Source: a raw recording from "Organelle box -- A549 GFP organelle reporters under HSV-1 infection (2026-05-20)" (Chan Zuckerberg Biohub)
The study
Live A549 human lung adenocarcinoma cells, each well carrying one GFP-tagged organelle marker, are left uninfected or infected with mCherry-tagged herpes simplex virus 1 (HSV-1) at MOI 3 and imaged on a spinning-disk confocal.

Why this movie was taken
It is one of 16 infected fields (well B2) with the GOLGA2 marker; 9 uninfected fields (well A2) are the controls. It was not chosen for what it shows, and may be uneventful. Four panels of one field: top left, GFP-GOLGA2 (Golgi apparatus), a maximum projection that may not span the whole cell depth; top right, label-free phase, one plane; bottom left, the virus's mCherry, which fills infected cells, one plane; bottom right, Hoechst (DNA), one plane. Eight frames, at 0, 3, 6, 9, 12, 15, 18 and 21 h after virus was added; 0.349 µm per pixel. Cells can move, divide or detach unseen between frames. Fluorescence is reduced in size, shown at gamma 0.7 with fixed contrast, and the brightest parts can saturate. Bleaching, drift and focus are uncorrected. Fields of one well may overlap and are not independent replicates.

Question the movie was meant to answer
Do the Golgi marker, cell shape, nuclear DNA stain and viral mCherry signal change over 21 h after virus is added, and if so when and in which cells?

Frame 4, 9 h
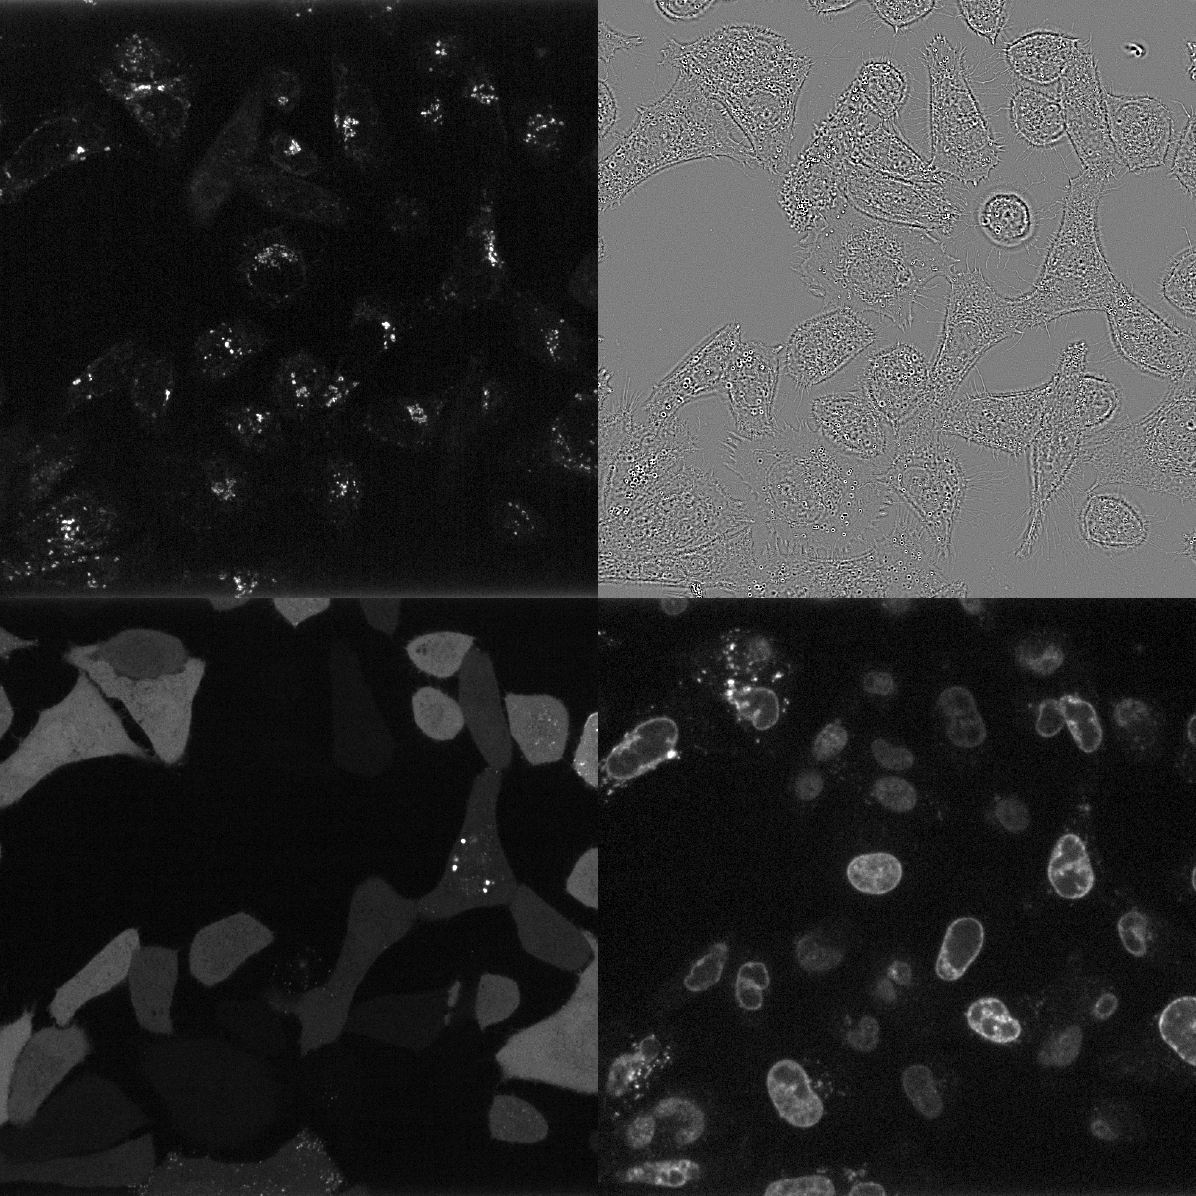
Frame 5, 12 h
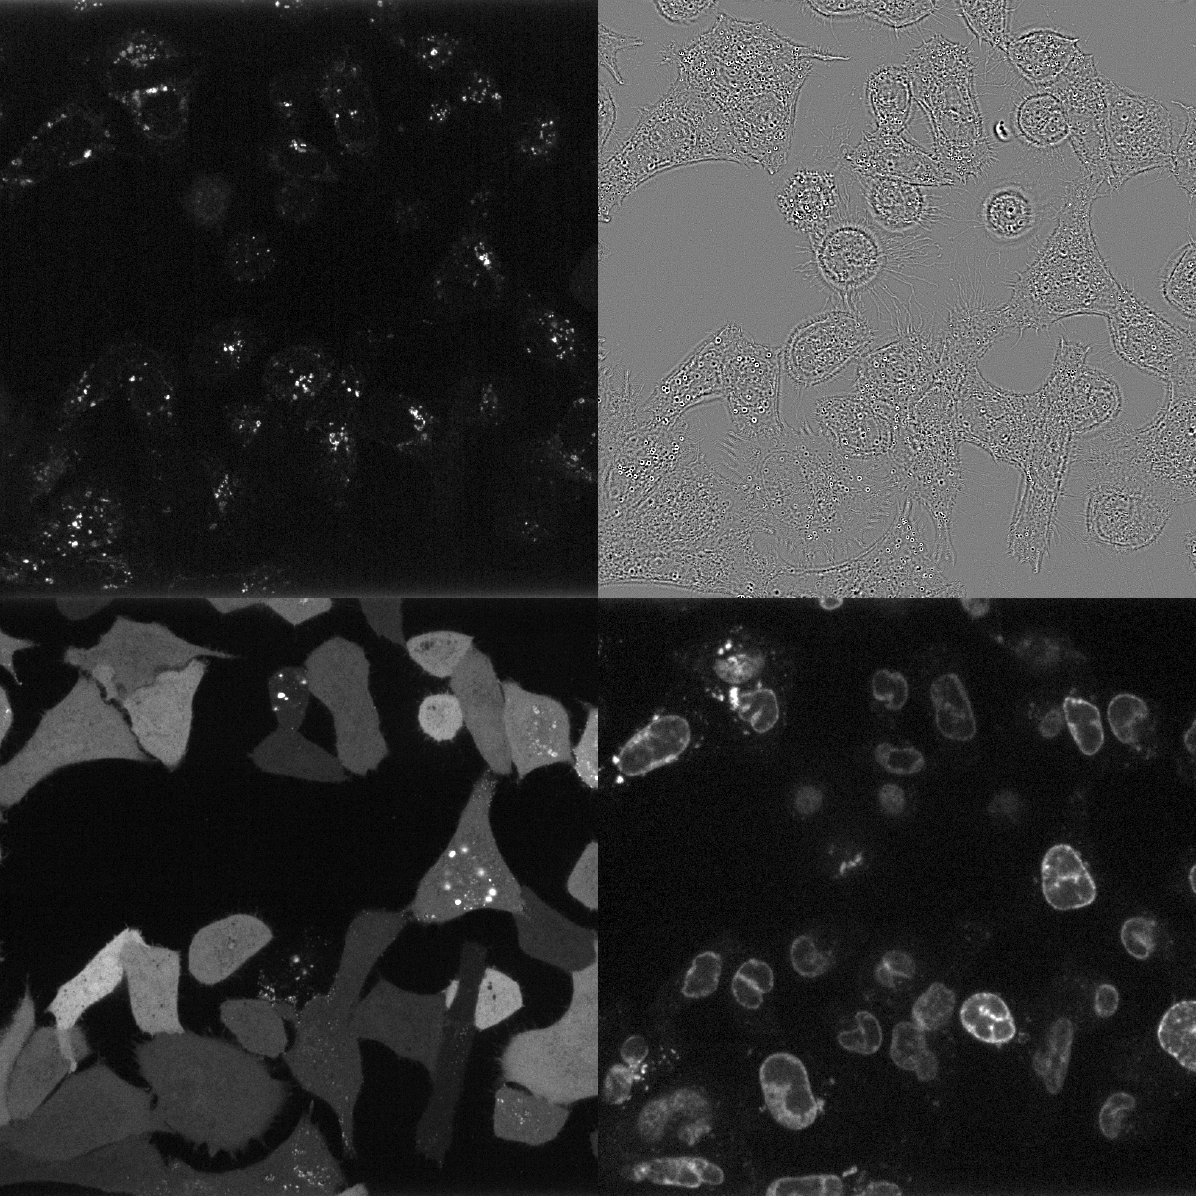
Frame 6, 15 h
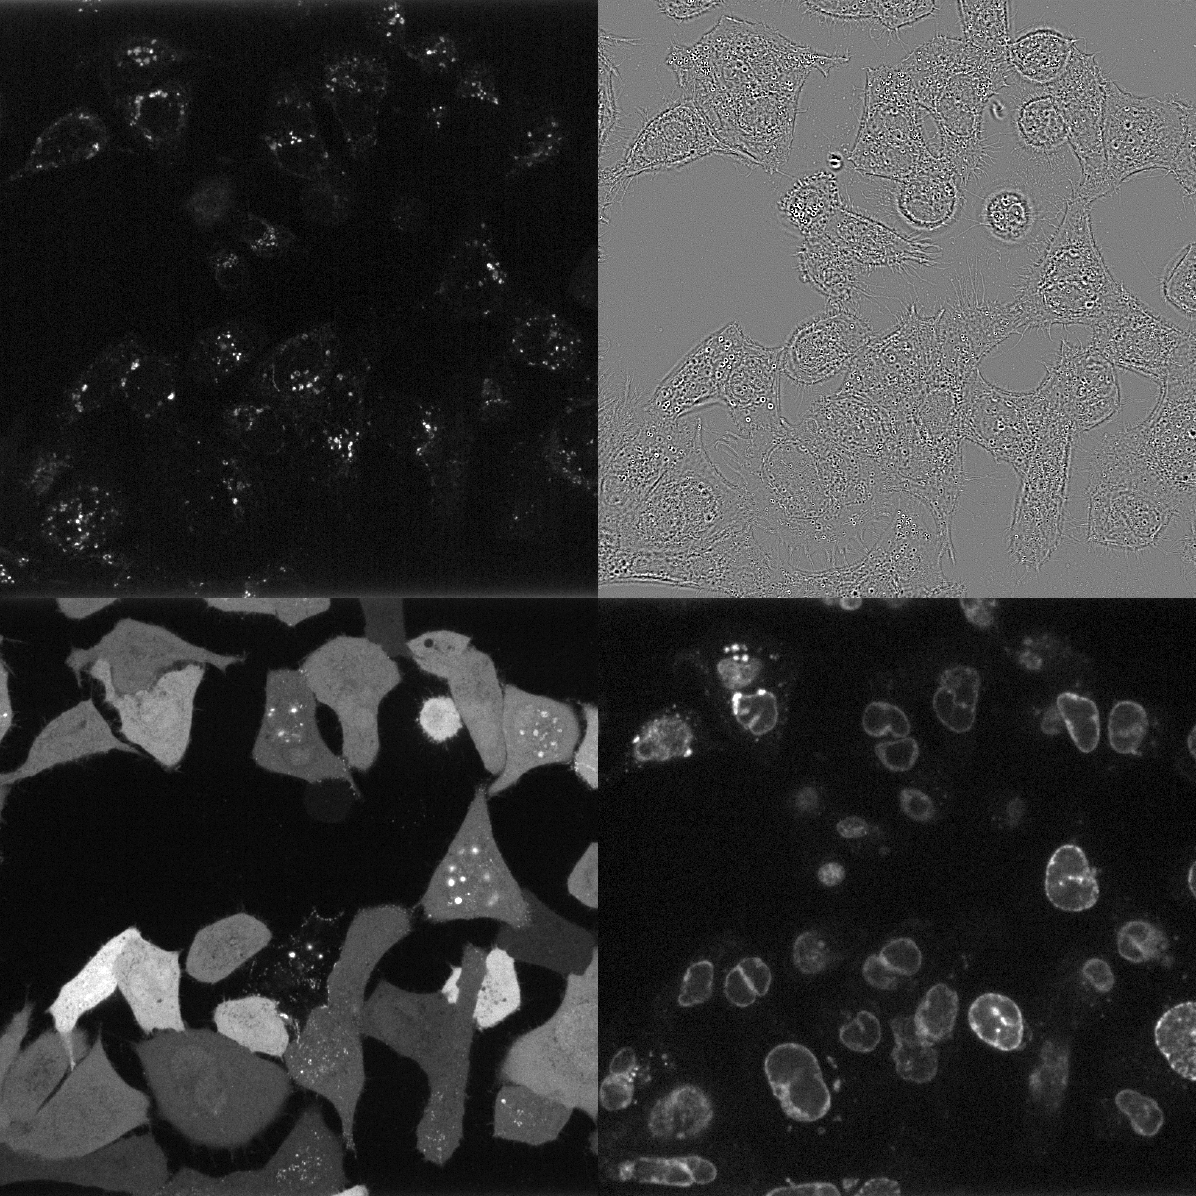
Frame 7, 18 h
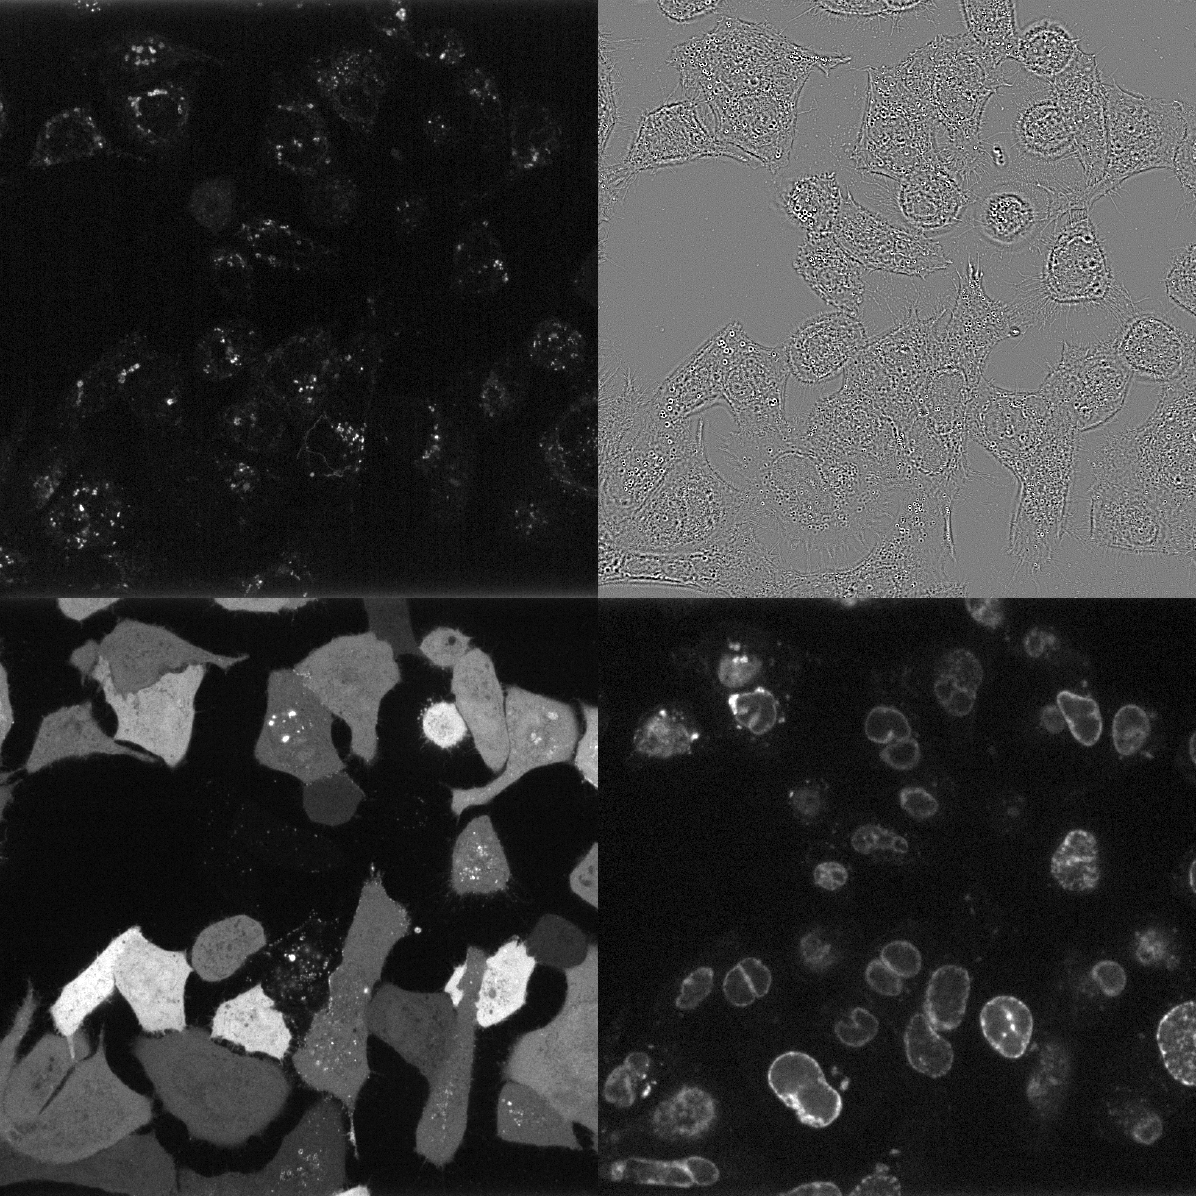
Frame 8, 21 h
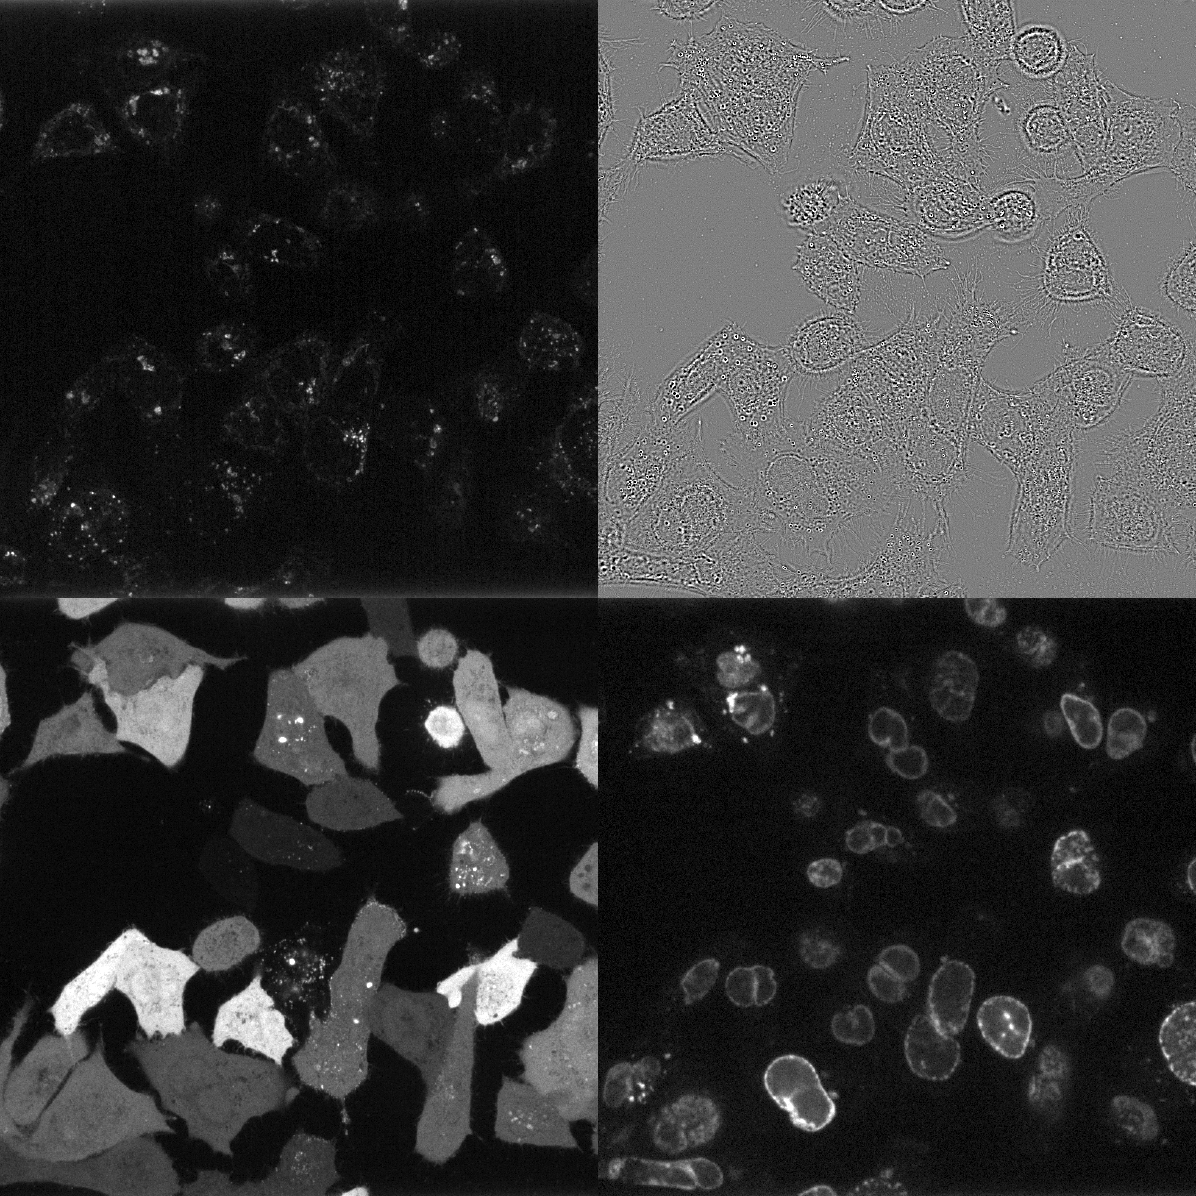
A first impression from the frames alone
Cell with infected-looking nuclei and scattered Golgi but almost only punctate mCherry for about 9 h or more. Seen: from 12 h this cell has hollowing nuclei and dispersed GOLGA2. Its mCherry is a growing set of bright puncta, with at most a faint haze through 21 h, while neighbours fill evenly. Established: replication compartments marginate chromatin, and the reporter should fill infected cells. Inference: the genome may replicate with poor reporter expression, the reporter may be sequestered or degraded in lysosomes, or the puncta may be neighbours' material taken up by a cell that is stressed for another reason. If real, this class would be miscalled uninfected by reporter gating.

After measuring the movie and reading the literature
Some infected cells show spotty, not filling, mCherry
In two cells across four herpes-infected fields, the virus's red signal stayed mostly as bright spots with only a weak even glow up to 21 hours; in the clearest cells the spots begin inside the nucleus, which resembles a tagged viral shell protein, but this was not tested directly.

What cannot be tested comes first. No viral construct is named, mCherry and Hoechst are single planes, and no capsid or lysosome stain exists here, so the cause stays inferred.

The cell is real. Puncta appear at 9 h and are bright, partly clipped by 15-21 h, while its diffuse level stays far below the typical infected cell (shell median 24.5-34.2 against 208-215 at 15-21 h). Some diffuse signal is present and exceeds neighbour haze. Nuclei are hollow by measurement from 15 h, not at 12 h. The Golgi marker spreads, though single control cells reach similar values. Its mCherry exceeds every control nucleus from 12 h, so it is very likely infected.

It is rare: two cells in four infected movies, all from one well, stay punctate with little fill to 21 h. At least two others are punctate first and fill later.

Where do puncta start? Among all low-fill nuclei with nearby puncta at 9 h, 60 of 96 puncta are nuclear against 28.6 expected, and 7 of 10 objects exceed expectation; at 12 h 40 of 101 are nuclear against 25.3 expected, with one object at 0 of 19. Two cells not chosen by position are strongly nuclear (12 of 12; 25 of 32); a third was chosen for nuclear foci and does not count as a test. The reported cell does not itself show an early nuclear start: p=0.13 at 9 h, 0.54 at 12 h, 0.0069 only at 21 h. Mask registration is good to only several pixels.

A nuclear start with later outward puncta is how tagged capsid protein behaves in published work, and tagged VP26 can also aggregate in nuclei. I therefore favour a structural-protein-bound mCherry, at about 65%. Coexistence with filled cells could reflect a mixed stock, as in a deliberate two-virus experiment, or one virus making both forms; the movies do not separate these.

The warning about miscalling is weakened. A mean-intensity gate set on uninfected cells would catch this cell from 12 h. Only a high gate, or one demanding even fill, would miss it; at 9 h it is within the control range.

Data handling: GFP is a maximum projection, which could exaggerate or hide Golgi scatter. The mCherry puncta are not a projection effect, but clipping, gamma and 3 h sampling limit intensity and timing, and one plane cannot exclude puncta just above or below a nucleus.

Nearest known paper opened: PMC3116869. What is left as new is that this archive's well carries two mCherry patterns. Naming the construct, plaque-purifying the stock, and VP5 and LAMP1 staining would settle it.

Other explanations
1) One virus making both free and bound mCherry in varying proportion: about 35%. For: field_B_2_12 x~547 y~417 goes from foci at 9 h to fill by 18-21 h, and the reported cell has weak diffuse signal that rises. Against: 24 of 32 nuclei in the main movie at 21 h are fill only, though bright fill can hide foci. It shares the bound-protein reading, so it competes only with the mixed stock. 2) Free mCherry in nuclear inclusions or aggregates: about 15%. For: large round nuclear bodies. Against: many small puncta first. 3) Lysosomal sequestration or uptake from neighbours as the main cause: about 12% for the reported cell, whose early puncta are not nuclear-enriched; about 5% for the two cells with a nuclear start. 4) Overlying debris: about 3%; puncta persist and multiply within the outline over 12 h. 5) Uninfected stressed cell: about 3%; its mCherry exceeds every control nucleus from 12 h. 6) Bleed-through or noise: not supported.

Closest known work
Nearest, PMC3116869 (passages opened): pseudorabies VP26-mRFP gives red nuclear puncta early and cytoplasmic puncta later, beside a second virus whose dTomato fills cells; fill-only, puncta-only and dual-infected neurons are reported. Differs: two known viruses, pseudorabies, neurons. PMC8673650 (passages opened): HSV-1 VP26-mCherry with Hoechst on a spinning disk in Vero cells, capsids concentrated in chromatin-empty nuclear regions. Differs: known construct, no filling class described in the passages. PMC3432071 (passages opened): tagged VP26 can form nuclear aggregates depending on tag, cell type and stage. PMC5977239 (passages opened): HSV-2 VP26-mNeonGreen gives nuclear, cytoplasmic-punctate and membrane signal. PMC4234296 and PMC7948757: not opened, abstract openings only. Left as new: only that both patterns occur in this archive's well, which its record does not mention.

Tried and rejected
The reporter-gating warning came out mostly against: from 12 h the cell exceeds every uninfected nucleus measured in two control fields (71-98 per time; 12 h mean 34.9 against a maximum of 19.8, shell median 19.2 against 15.8; 21 h mean 90.2 against 26.5), so a control-set mean gate would catch it. At 9 h it lies inside the control range (mean 16.7 against a maximum of 19.1), as do many cells not yet filled. Pre-fill snapshot of an ordinary cell: rejected to 21 h for two cells, true for others. Bleed-through and noise not supported. Haze from neighbours as the whole diffuse floor: rejected. Script-labelled 'foci only' cells at 21 h in field_B_2_1 (534,123), field_B_2_9 (208,516) and field_B_2_12 (357,121) look filled by eye and were not counted. Raw whole-frame spot counts were not used, because noise in filled cells may add to them.

